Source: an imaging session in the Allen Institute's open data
# Inhibitory neurons in the visual cortex of a mouse that cannot wait

This mouse was learning to lick when a striped pattern rotated, and it had not yet learned to hold back. It tested the spout every three or four seconds. Each premature lick postponed the rotation, so the animal sometimes kept itself in front of one motionless picture for more than a minute.

The inhibitory neurons of its primary visual cortex were far from constant during those waits. Nearly all of them pulsed with each attempt, on average twice as strongly as they responded to a real rotation. Beneath the pulses, their activity dipped and then climbed as the wait dragged on, most of all in the cells that responded least to the rotation. When the mouse finally gave up, bursts of a 3.6 Hz rhythm became common, strongest in the cells that responded most. Through all of this, the population kept an accurate record of the picture on the screen.

## The circuit and the experiment

Cortical inhibitory neurons form several families. Parvalbumin cells restrain the cell bodies of excitatory neurons, and somatostatin cells restrain their dendrites. VIP cells mainly inhibit other inhibitory cells, while neurogliaform cells spread slow inhibition through the top layers. These families and their subtypes differ in how they follow vision and arousal (Bugeon et al., 2022, Nature). More activity among inhibitory cells therefore need not mean more inhibition of the cortex's output.

Here the calcium indicator jGCaMP8s was expressed across inhibitory families, with nothing to tell them apart. Eight stacked planes, 46 to 322 µm deep, were imaged about 11 times a second for an hour in one adult male. They span layer 1 to roughly the bottom of layer 2/3. Each depth is a single plane, and the focus drifted somewhat over the hour. The account rests on the 385 of 562 cell bodies that had clear signals. Activity is fluorescence above baseline (ΔF/F) in percent, and differences are given in percentage points.

The task was the first stage of change-detection training (Garrett et al., 2020, eLife). A static grating stayed on the screen and made 239 quarter turns among four positions: 0°, 90°, 180° and 270°. A lick within a second of a change earned water, and 15 changes came with a free drop.

For 43 minutes the mouse worked. It spoiled 77% of trials by licking early, typically in two-lick bouts that came 3.5 s apart. It did see the changes: when it was actively licking, it responded to 75% of them, against 47% expected from its habitual timing. Then it largely quit, and rewarded detections fell from 80 of 130 changes to 4 of 94. It never ran for any length of time, but only twitched or rocked the wheel. No pupil or eye measurements were available, so statements about arousal are inferences.

## Almost every cell pulses with each attempt

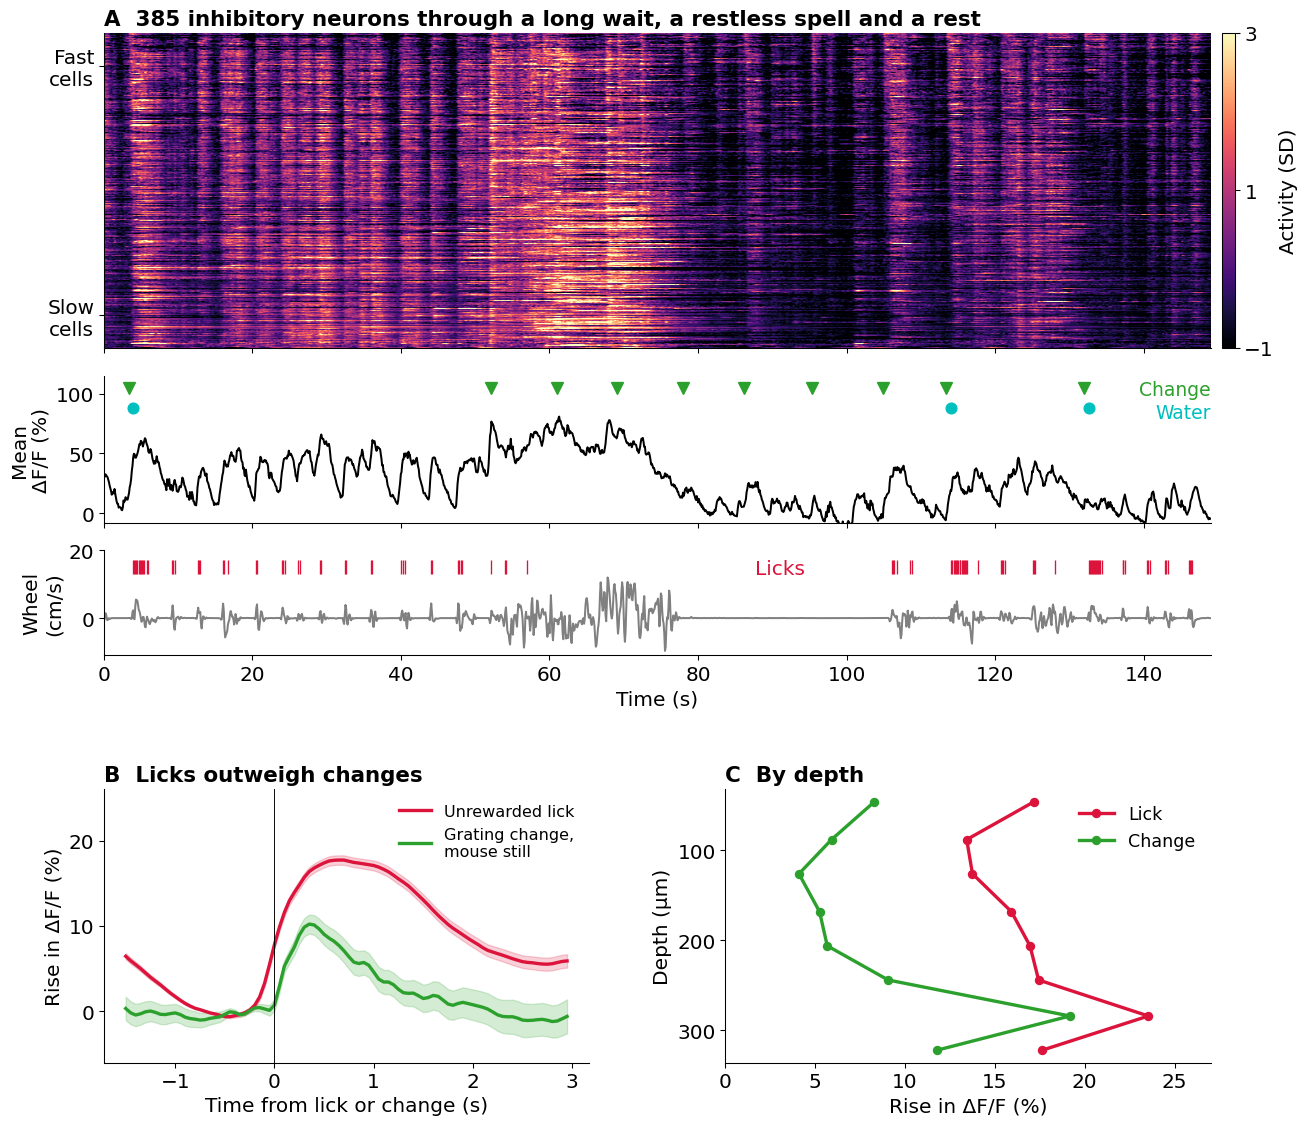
*A: cells ordered by their response to a change, above the population mean and the behaviour. B: average responses. C: responses at each depth.*

Across 393 unrewarded lick bouts in front of an unchanging grating, 378 of the 385 cells became more active and three became less active. The population rose by 17 points. The rise began about 0.15 s before the tongue touched the spout, together with a twitch of the wheel, and peaked 0.7 s after contact.

A grating change with the mouse motionless, which mostly happened after it quit, raised the population by only 8 points and excited 258 cells. This visual response depended strongly on depth. It was 8 points in layer 1, dipped to 4 at 126 µm and reached 19 at 284 µm. The lick pulse was much more even, at 13 to 24 points in every plane. On held-out stretches of the session, licks and wheel movement predicted 49% of the variance in mean activity, and the gratings predicted 3%. For the median single cell, the figures were 25% and 5%.

The pulse is not specific to licking. Thirty-seven wheel twitches without a lick recruited the same cells in nearly the same proportions (correlation across cells, 0.89). Nor does it track the size of the movement, since the smallest twitches came with a pulse of 16 points and the largest with 17. That constancy, and the almost uniform sign, also argue against movement of the brain under the microscope. The pulse survived in 357 cells after all the glow from surrounding tissue was subtracted.

The likely cause is a brief, widely broadcast signal that accompanies the start of an action. Acetylcholine and noradrenaline axons across the cortex are known to follow whisker movements and arousal (Collins et al., 2023, eLife), and could supply it. An eye movement that shifts the stripes on the retina could also contribute. Late in the session the population also pulsed 59 times with neither a lick nor a twitch, though whether for the same reason is unknown.

## Activity dips, then climbs through a fruitless wait

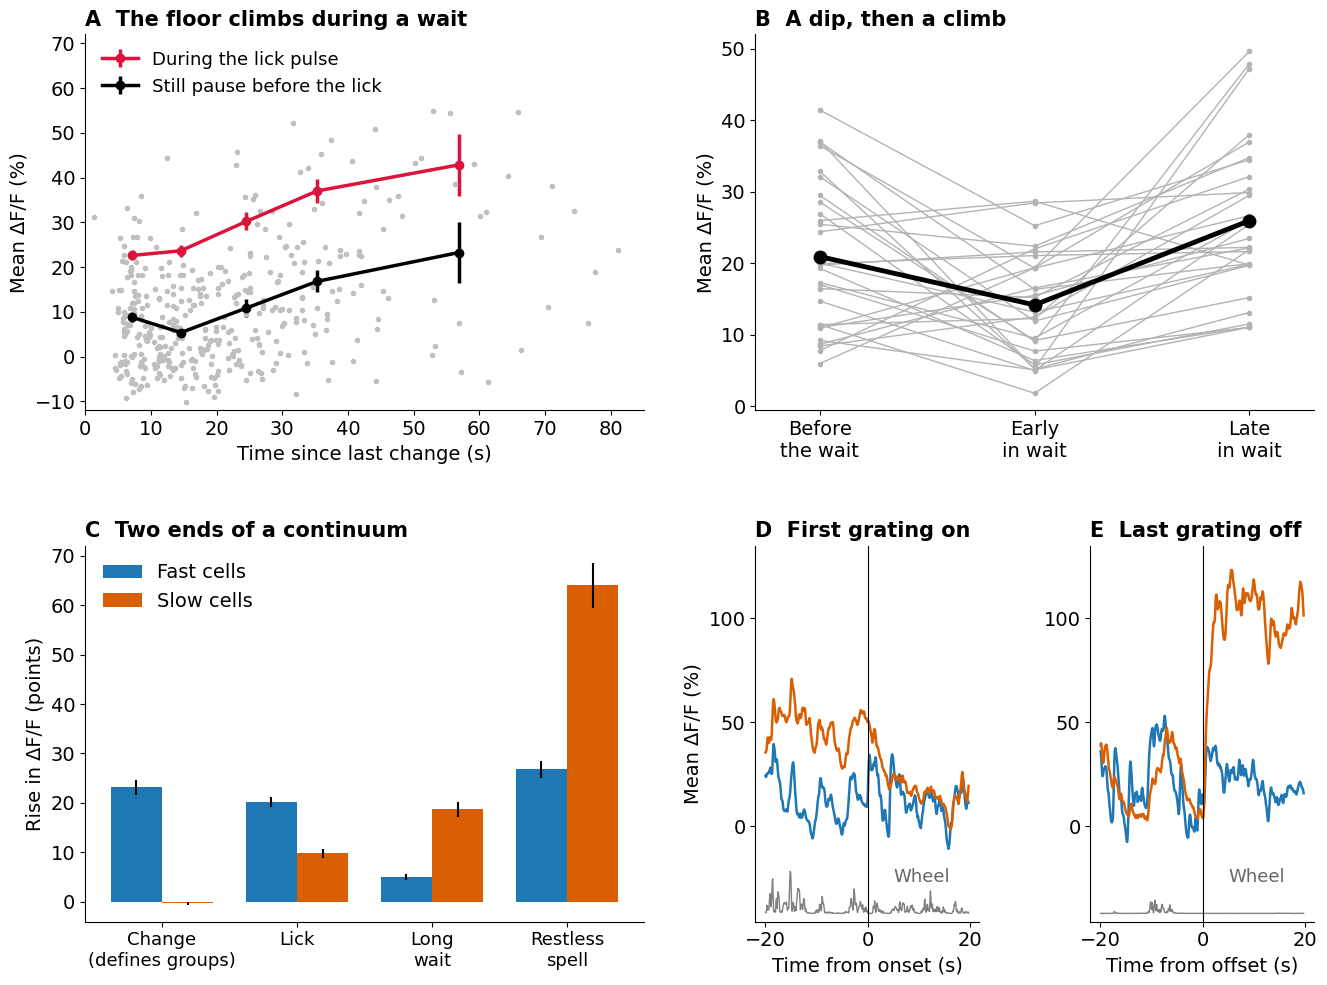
*A: grey dots are single pauses between licks, and lines are averages across waits. B: each grey line is one long wait, and black is the mean. C to E: the fifth of cells most responsive to a change (fast, blue) and the least responsive fifth (slow, orange). D and E are single events.*

On 29 occasions the mouse held off the next change for 30 to 86 s. Mean activity was 14% early in these waits, 8 to 18 s after the previous change, and 26% shortly before they ended. It rose in 28 of the 29 waits and under all four gratings. Of the 385 cells, 292 climbed reliably and one declined. More than half of this climb was recovery from a dip, since activity had averaged 21% before the change that began the wait.

What climbed was the floor between pulses. In the motionless pauses just before a lick, activity stood at 5% when the wait was 10 to 20 s old and at 17% when it was 30 to 45 s old. It reached 23% in the six waits that supplied later pauses. The pulses rode on top with little change in size.

Movement explains some of this. The mouse licked slightly less late in a wait but moved the wheel about 40% more. Allowing for both reduced the 12-point climb to 8, or to about 5 when the whole preceding half minute of behaviour was counted. Activity still rose in 10 of the 11 waits in which movement did not increase. The climb also remained when the last ten seconds of each wait were set aside, so it is more than a prelude to whatever ended the wait.

One guess is that arousal builds as attempts keep failing, something like frustration. Another is that water calms the circuit and the calm wears off. A third is that the unchanging grating gradually loses its power to suppress certain cells. This session cannot separate them, because 28 of the 29 waits began with both a new picture and a reward.

The climb behaves more like a lingering state than a tidy clock. Across the working period, activity 8 to 18 s after a reward was 4 to 5 points lower than before it. Yet when a long wait ended in reward, activity fell in only 12 of 23 cases. The climb also averaged 17 points in the earlier waits and 8 in the later ones, though single waits varied too widely to establish a steady decline.

## Fast cells and slow cells divide the work

The cells lay along a continuum, which is easiest to describe by its ends. The fifth that responded most to a change, the fast cells, sat at a median depth of 284 µm. Their fluctuations lost half their self-similarity in 0.9 s. The least responsive fifth, the slow cells, sat at a median of 126 µm and took 6.6 s. Differences in calcium handling may add to this contrast.

Fast cells rose by about 22 points for a change and by nearly as much for a lick, but gained only 5 over a long wait. Slow cells rose by 10 points for a lick, peaking about 0.7 s later than the fast cells, and gained 19 over a wait.

The nearest thing to running was a series of 15 restless spells, in which the mouse rocked the wheel continuously for 5 to 23 s and hardly licked. These excited 337 cells and suppressed none. The size of the effect varied widely, from 6 to 88 points across the middle 80% of cells, and each cell's share was consistent between early and late spells (correlation 0.84). Slow cells rose by 64 points and fast cells by 27, though relative to each cell's usual fluctuations the gap was only 1.4-fold. Brief and sustained movement thus favour opposite ends of the population, perhaps partly because a slow calcium signal accumulates for longer.

The two ends of the session gave an unplanned clue to what the slow cells are. When the first grating appeared, they fell by 32 points, although the mouse also moved less. When the gratings stopped, with the wheel motionless, they leapt by about 80 points and stayed high for the remaining 20 s. Fast cells showed little sustained change either time. Cells that had climbed most during waits tended to leap most (correlation 0.49). Each event happened only once, and surprise could have caused the leap, but together they suggest that the grating had been holding the slow cells down.

High-contrast gratings are known to suppress many VIP cells, which are also excited during locomotion (Millman et al., 2020, eLife). Parvalbumin and somatostatin cells that respond to gratings are almost always excited by them (Bugeon et al., 2022). A reasonable guess is that the slow end is rich in VIP and related upper-layer cells, and the fast end in parvalbumin cells. If so, a long wait may loosen inhibition on excitatory neurons even as the inhibitory average rises.

## The cells distinguish gratings of the same orientation

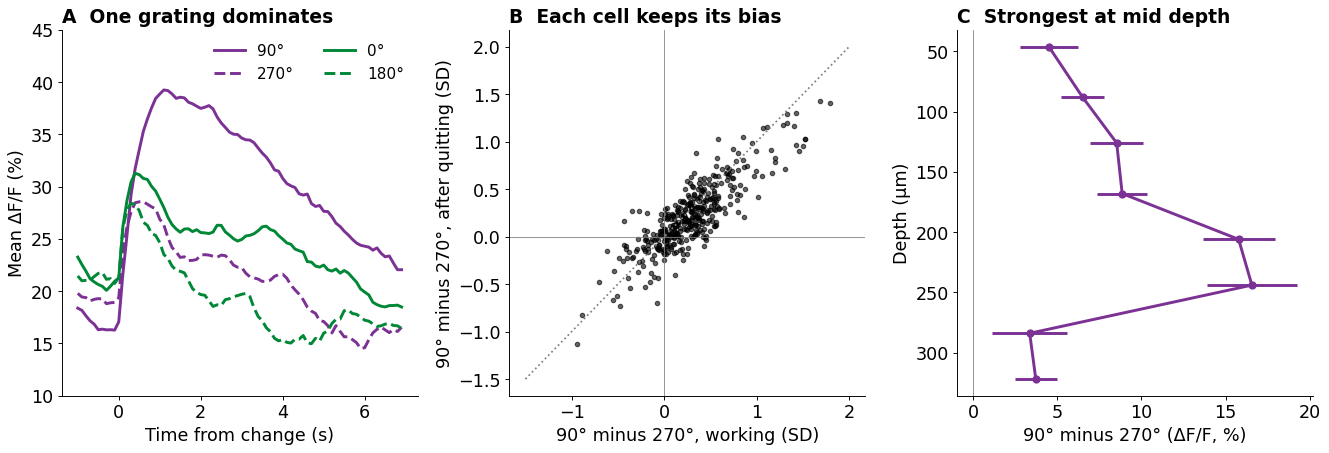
*A: population activity after a change to each grating. Lines of one colour share an orientation. B: each dot is a cell, in units of its own standard deviation. C: the average bias at each depth.*

The 90° and 270° gratings have stripes running the same way, so a cell that cared only about orientation would treat them alike. Most of these cells did not. Between 2.5 and 7 s after a change, with licking and movement allowed for, 204 cells were more active under 90° and 31 under 270°. The 0° and 180° gratings were told apart by 91 cells. Only a third of the reproducible difference among the four gratings was due to orientation. The rest lay between gratings that shared one.

The preferences were lopsided. Of 323 cells that distinguished the gratings, 215 favoured 90°. The bias held whichever grating came before, and it held when the mouse stayed still (mean activity 17% under 90°, 8% under 270°). It was largest at 206 to 244 µm, about 16 points, and fell to 3 or 4 points in the two deepest planes. The strongest lasting bias therefore sat just above the strongest brief response to change.

The probable explanation is that a half turn moves the light and dark bars. A patch of cortex 400 µm wide views a small part of the screen, so its cells would share much the same bar or edge. Inhibitory neurons that pool their neighbours' activity would inherit that shared bias. This remains an inference, because the exact images and the direction of gaze were unavailable, and the bias changed only weakly across the imaged patch. It should not be read as a general preference of inhibitory cells for one angle.

## The picture's signature outlasts the mouse's interest

Despite the large swings in overall activity, the pattern across cells identified which of the four gratings was showing on 97% of held-out presentations, measured 2.5 to 4 s after the change. Thirty seconds into a long wait it was still correct in 28 of 29 cases. Whatever drives the climb, the picture has not simply faded from the cortex.

Preferences also survived quitting. Each cell's bias between 90° and 270° was nearly the same before and after (correlation 0.85). Among 296 cells selective while the mouse worked, 74% kept their favourite grating, against 48% expected from the general popularity of 90°. A readout learned during work was up to 92% correct afterwards.

The first response to a change survived as well. With the mouse still beforehand, the population rose by 7.3 points in the first quarter second on 61 detected changes, and by 7.3 points on 84 missed ones, most of which came after quitting. Within the working period, however, missed changes evoked only 5 to 6 points. With only about 20 such misses, this is a hint that weaker responses went with lapses while the mouse was still trying.

Water added little to the immediate population response. Activity in the first second was 31% for rewarded bouts and 29% for unrewarded ones, though it stayed high for longer while the mouse drank. Reward is known to recruit VIP cells across the cortex (Szadai et al., 2022, eLife), but here it cannot be separated from the licking and the change that came with it.

Together these results suggest that stable visual wiring sets each cell's preference, and that behavioural state adds its own swings without erasing it. These cells still signalled the changes that the mouse ignored after quitting, so the quitting probably arose beyond this circuit.

## A 3.6 Hz rhythm grows when the mouse quits

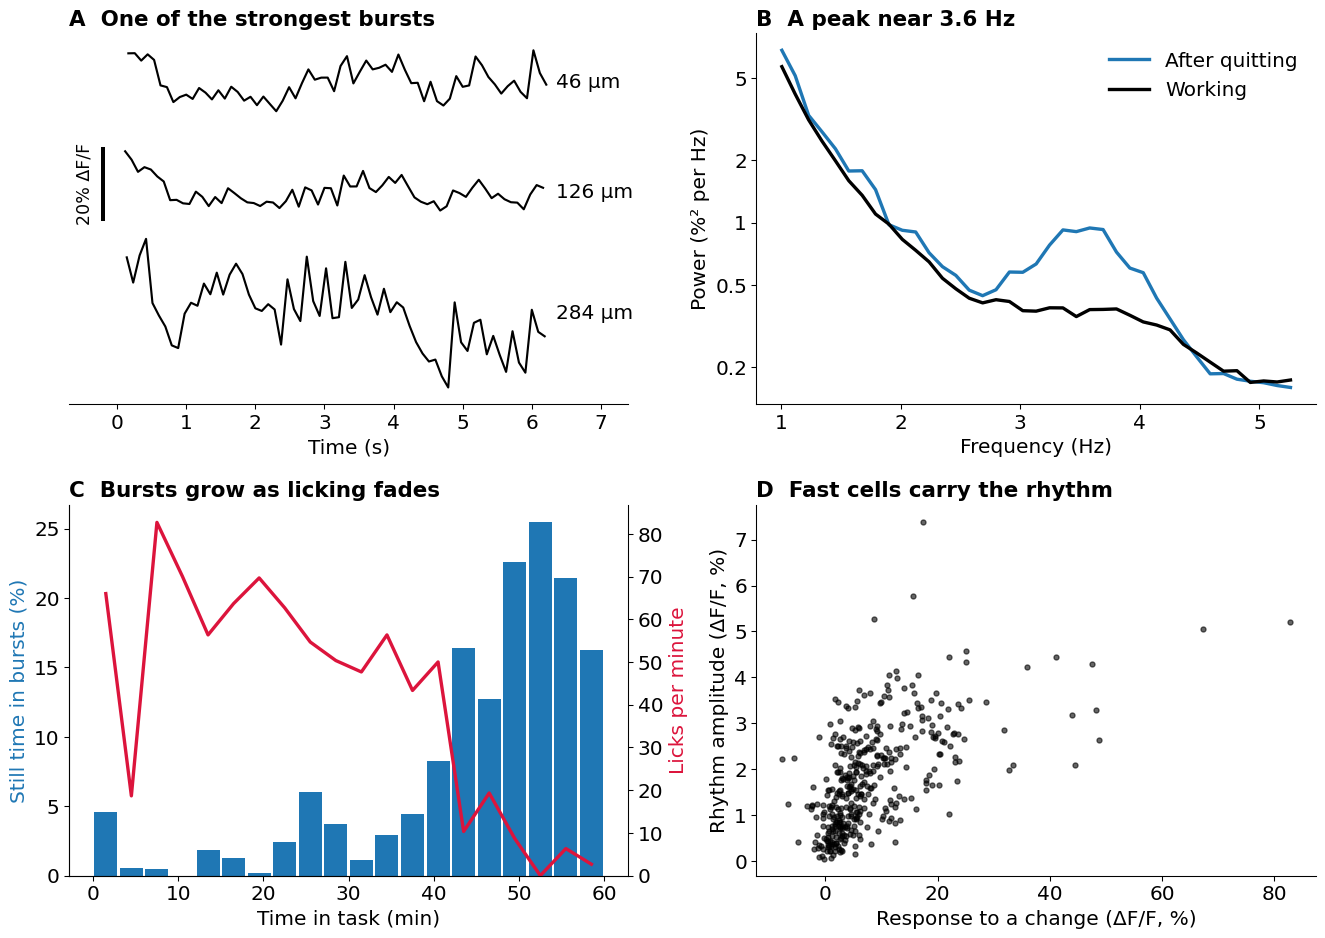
*A: mean activity in three planes during a burst. B: the spectrum of population activity. C: bursts and licking across the hour. D: each dot is a cell.*

Quitting barely altered mean activity, which was 23% before and 25% after, but it changed the timing. The population broke into bursts of oscillation near 3.6 Hz, typically about a second long and at most 4.6 s. Bursts filled 4% of motionless time while the mouse worked and 19% afterwards. They occupied about 1% of the time it spent moving.

Part of the increase reflects longer rests. Once the mouse had been still for four seconds, bursts filled 11% of the time during work and 21% afterwards. Bursts also clustered in the ten seconds after a change, and changes came twice as often once licks no longer delayed them. Even within those ten seconds, bursts were three times as common after quitting.

In all, 333 cells followed the rhythm seen in the other planes, and 330 of those rose and fell within a quarter cycle of it. The surrounding tissue oscillated too, but 291 cells kept the rhythm with all its glow subtracted. Fast cells oscillated three times as strongly as slow cells, and the two deepest planes two to three times as strongly as the upper ones. A cell's response to a grating change predicted its share of the rhythm (rank correlation 0.63).

Unexpectedly, the rhythm depended on the picture. After quitting, bursts filled 32% of still time under the 90° and 270° gratings, but only 7% under 0° and 180°. It thus followed orientation, treating as equals two gratings that mean activity separated sharply. Breathing or heartbeat would hardly depend on stripe orientation or single out visually responsive cells. The small delays between the scanning of successive planes also fitted a true 3.6 Hz wave, and not a faster pulsation sampled too slowly.

Electrical recordings show a 3 to 6 Hz rhythm in the visual cortex of awake, immobile mice. It is strongest in layer 4, the main target of the visual thalamus, and has been likened to the primate alpha rhythm (Senzai et al., 2019, Neuron). Visual stimuli can trigger bouts at a similar frequency (White et al., 2026, Communications Biology). The bursts here are probably the same phenomenon. A loop between thalamus and cortex, free to oscillate as arousal falls, would most strongly drive the deep, visually responsive inhibitory cells. Why one orientation favours it is unknown. One guess is that the two orientations deliver different amounts of input to that loop.

## What one session can say

In this mouse, inhibitory cells tracked behaviour on three time scales: a pulse with each attempt, a dip and climb over tens of seconds of waiting, and a rhythm that grew with stillness and withdrawal from the task. Fast, deeper cells followed the changes and the rhythm most strongly, and slow, shallower cells climbed most. The cell families, the transmitters and the effect on excitatory neurons were not measured. If the climb reflects failed attempts or the fading effect of water, it should disappear in a mouse that watches equally long without trying or drinking. If it reflects the unchanging picture, it should appear in that mouse too.

